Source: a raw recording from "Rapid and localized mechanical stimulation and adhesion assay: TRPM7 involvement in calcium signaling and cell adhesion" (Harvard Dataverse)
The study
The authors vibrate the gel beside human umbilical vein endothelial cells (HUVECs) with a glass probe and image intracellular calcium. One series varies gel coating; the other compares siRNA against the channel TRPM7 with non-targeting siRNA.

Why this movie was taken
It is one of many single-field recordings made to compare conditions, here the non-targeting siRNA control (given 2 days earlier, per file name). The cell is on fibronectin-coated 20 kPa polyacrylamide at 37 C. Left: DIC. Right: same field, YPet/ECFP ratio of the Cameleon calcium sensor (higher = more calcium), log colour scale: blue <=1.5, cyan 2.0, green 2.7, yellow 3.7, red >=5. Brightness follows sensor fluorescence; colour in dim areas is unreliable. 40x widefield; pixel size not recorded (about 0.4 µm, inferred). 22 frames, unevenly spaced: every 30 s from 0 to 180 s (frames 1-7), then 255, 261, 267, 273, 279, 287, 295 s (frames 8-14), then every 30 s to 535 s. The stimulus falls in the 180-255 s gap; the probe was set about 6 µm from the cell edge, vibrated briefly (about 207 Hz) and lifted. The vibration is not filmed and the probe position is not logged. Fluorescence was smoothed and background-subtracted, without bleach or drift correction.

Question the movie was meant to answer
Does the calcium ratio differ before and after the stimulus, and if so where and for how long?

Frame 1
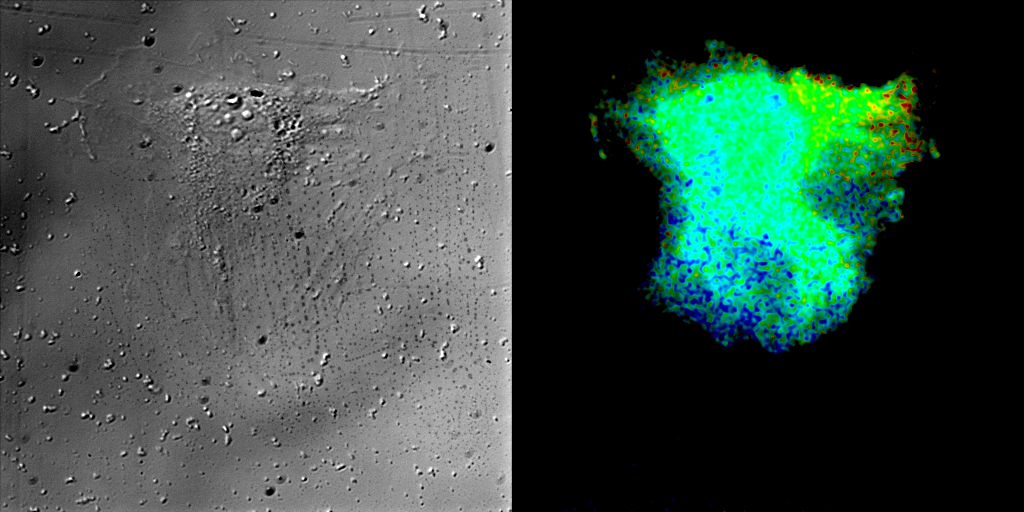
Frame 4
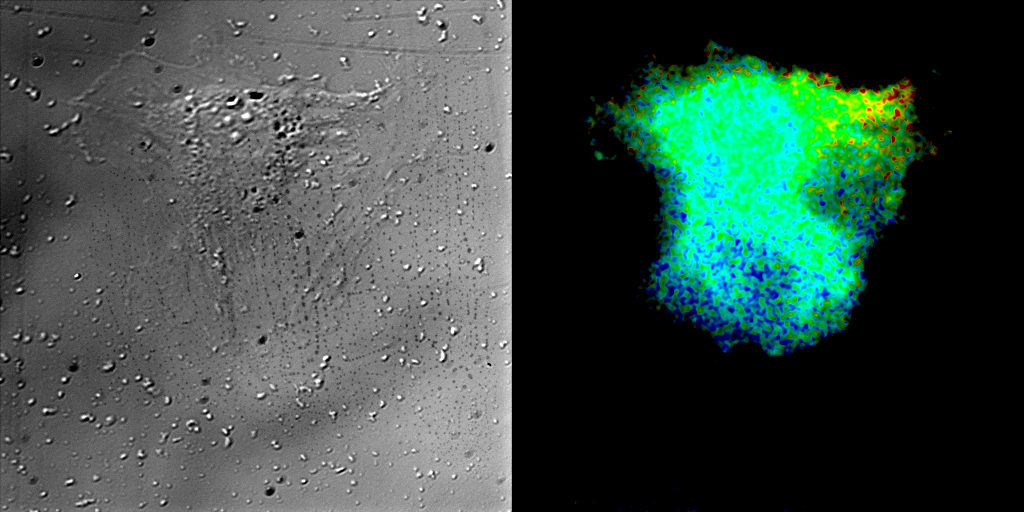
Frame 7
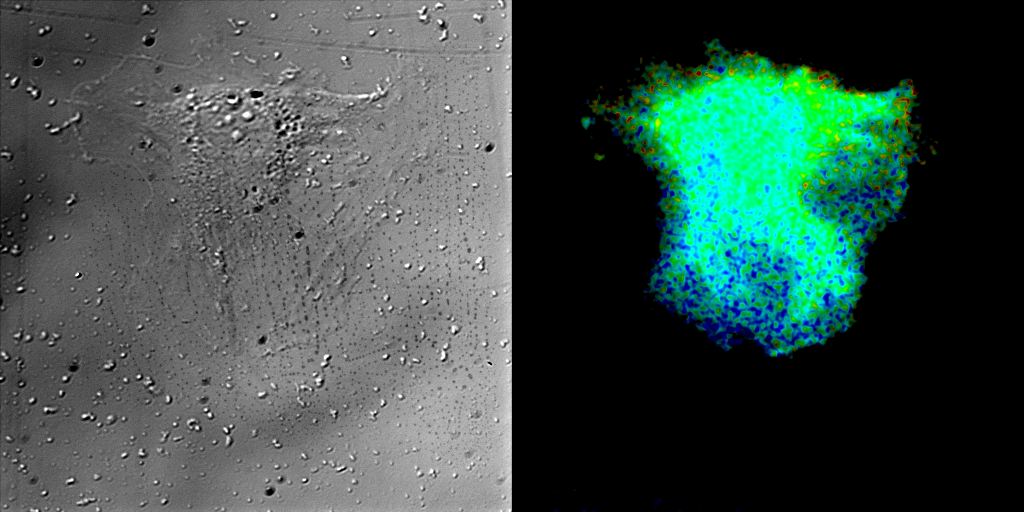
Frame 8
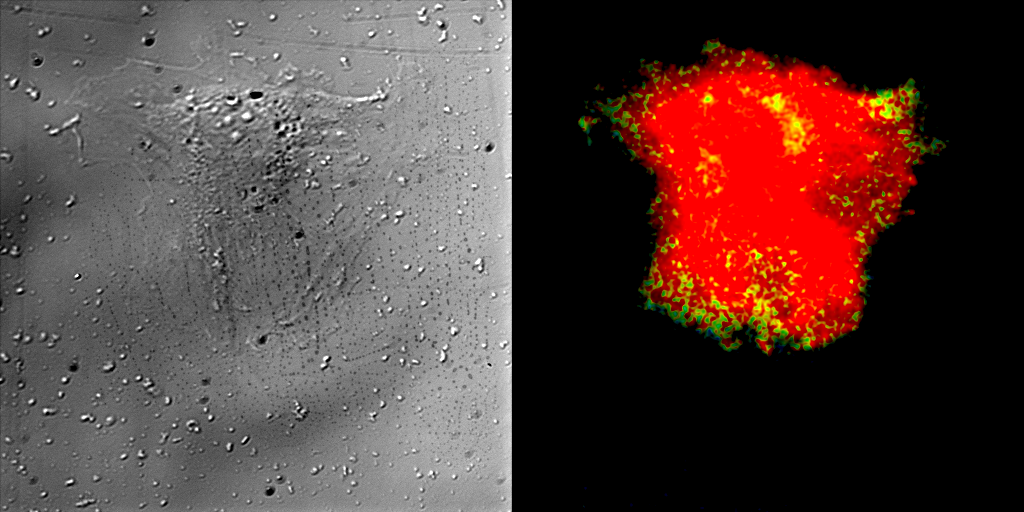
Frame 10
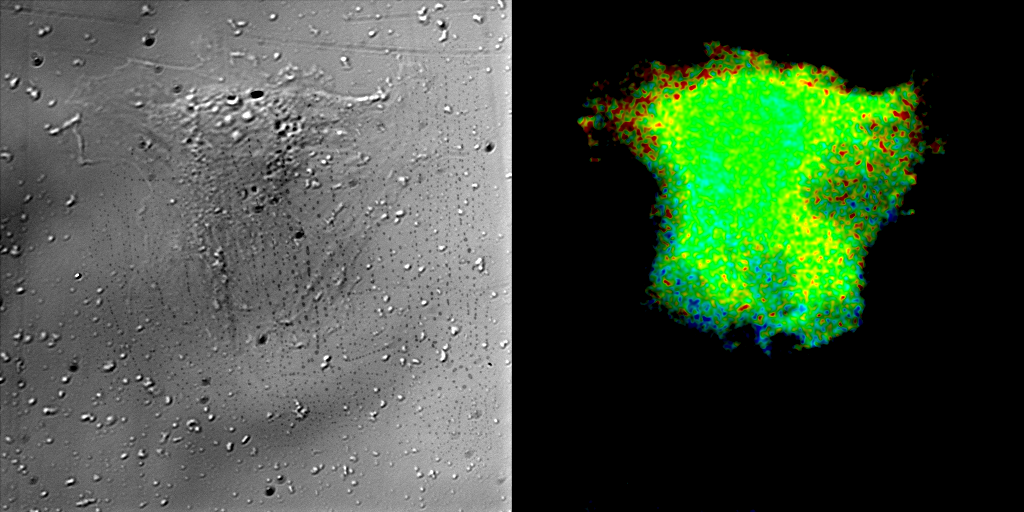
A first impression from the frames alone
A corner arm flickers at rest, rises least after vibration, then stops visibly flickering. Seen: the arm's ratio swings between about 2.5 and 3.5 across frames 1-7 while the body holds about 2.2. At frame 8 the arm reaches only about 3.5-4.7 while the body is at 5 or more, and from frame 13 on it stays near 2.3-2.6. Its taut edge creeps inward both before and after. Inference: tension-gated local entry, or release from a local store, may have been active before the stimulus. The global transient or loss of tension at yielding adhesions could then have silenced it, through channel inactivation, store depletion or PIP2 loss. Local buffering, or channels already used or desensitised, could explain the small rise. The arm is thin, and 30 s sampling cannot resolve single events.

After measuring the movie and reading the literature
A corner arm's resting calcium flicker stops afterwards
In one of six blood-vessel-lining cells examined, a calcium-sensor signal rose and fell repeatedly in a single stretched corner while the rest of the cell stayed steady, and this was not seen again after a vibration that was followed by a whole-cell calcium rise, although one cell cannot show that the vibration stopped it.

Two tests this claim needs could not be run: opposite changes in raw YPet and ECFP, and an unstimulated recording. A substitute brightness test was inconclusive. Calcium is therefore inferred, and cause is untested.

What is seen: before the stimulus, this endothelial cell held a steady ratio almost everywhere except its upper-right arm. There the ratio rose to about 3.0-3.4 in four of seven frames and otherwise sat at 2.5-2.7, while body and nucleus varied by about 1%. The swings were shared across the arm and adjoining lamella, largest at the tip and fading towards the nucleus. The most variable of 291 overlapping dim patches elsewhere had less than half the tip's variability. Channel misalignment or background error, fitted on the rest of the cell, predicted almost none of it. The supplied movie is smoothed, background-subtracted and colour-coded; further blurring, brightness thresholds and region choices do not create or remove the effect, and it does not follow focus or drift. An error made before encoding cannot be fully excluded.

The claim that the arm responded least to vibration is half secure. Its fold rise was smallest, but its baseline was raised, the scale stops at 5, the onset was not filmed, and the bottom edge was as low in absolute terms.

After the whole-cell transient the arm settled at its former trough level. From 325 to 535 s its variability was about one sixth of baseline, with no high reading in eight frames (permutation p=0.0014-0.022). These tests are post hoc, in one cell. A small corner spot at 325 s and a brief bottom-left rise at 415 s show that local events were not wholly absent. DIC focus softened late, though sensor sharpness did not.

Cause cannot be told. The arm was already quiet at 120 and 180 s, and its edge moved inward both before and after the stimulus at three of four positions, so a burst ending by itself or slackening tension remain possible. None of five other movies showed a flickering region or a large transient, so they neither repeat nor refute silencing and say nothing about TRPM7.

The source paper noticed no flickers, blaming slow imaging, and suggests studying flickers with mechanical stimulation. The nearest opened work reports peripheral Piezo1 flickers at traction sites; local pulses at cell fronts and global signals terminating puffs are also known. What is left as new is the minutes-long quiet after vibration in one cell: an unreplicated lead.

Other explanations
1. Spontaneous end or sporadic bursts unrelated to vibration (about 0.35). For: frames 5 and 7 already equal the late level; few events. Against: 0/8 vs 4/7 (p=0.026); permutation p=0.0014-0.022; no significant pre-stimulus decline (p=0.32). None of these excludes a burst ending by itself.

2. Geometry or tension: the arm retracts and activity fades (about 0.2, overlaps rival 1). For: edge moves inward at three of four positions, tracked area falls from 2,165 to 1,761 px. Against: movement continues through the stimulus without a clear step while variance falls sharply; edge-tracking gives the same result. Tension itself was not measured.

3. Optical or ratio artefact (about 0.15-0.2): background, registration, sequential exposures, defocus. For: ratio raised near thin edges; late DIC defocus; brightness test inconclusive. Against: dim controls flat, model predicts almost nothing, blur-insensitive, no relation to sharpness or drift, and present where brightness exceeds 0.8.

4. Light exposure or bleaching (about 0.05). Against: tip brightness stable.

5. For the small rise alone: ceiling, raised baseline and missed onset (about 0.7) rather than local desensitisation.

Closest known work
Nearest opened: PMC6685976 (passages): Piezo1 calcium flickers near force-producing adhesions, more often at the periphery, without external force, needing MLCK. Same: local resting activity at likely traction sites. Differs: millisecond, sub-micron events; passages read show no vibration or silencing after a global rise. Left as new: only the quiet after a vibration-evoked whole-cell transient, in one HUVEC.

PMC4422584 (opened, source): same cells and stimulus; states no flickers were noticed; does not analyse resting local fluctuations or their fate.

PMC4421034 (opened passages, review): local pulses at the migrating front, IP3-receptor and TRP sources, front store depletion. Differs: no vibration followed by silence in the passages read.

PMC7253181 (opened passages): puffs stop before the peak of global IP3-evoked signals through partial store depletion. Same: a global signal can suppress local events. Differs: HEK cells, second-scale, not minutes of quiet in an endothelial arm.

PMC3203865 (opened passages): same group and sensor, HUVEC vibration, entry then IP3-driven release; no resting local flicker found in passages read.

PMC3505761 (Wei 2009) and PMC4912378 (Visser 2013): could not be opened; known only through the source paper's discussion.

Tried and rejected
Dim-region noise: rejected, matched patches reach 0.048 at most before the stimulus against up to 0.122 in the arm. Channel shift plus background error: rejected as main cause. Loss of the moving edge from a fixed region: rejected. Defocus, extra smoothing and choice of region or threshold: rejected as main cause. Whole-cell oscillation: rejected, nucleus and body flat. Bleaching, repeated frames: rejected. Reciprocal channel test using display brightness: inconclusive. Arm as the uniquely lowest region at frame 8: rejected in absolute terms. Complete absence of later local events: not supported, frame-15 corner spot and bottom-left rise in frame 18. My earlier statement that most edge movement preceded the stimulus: withdrawn, it is divided and position-dependent.

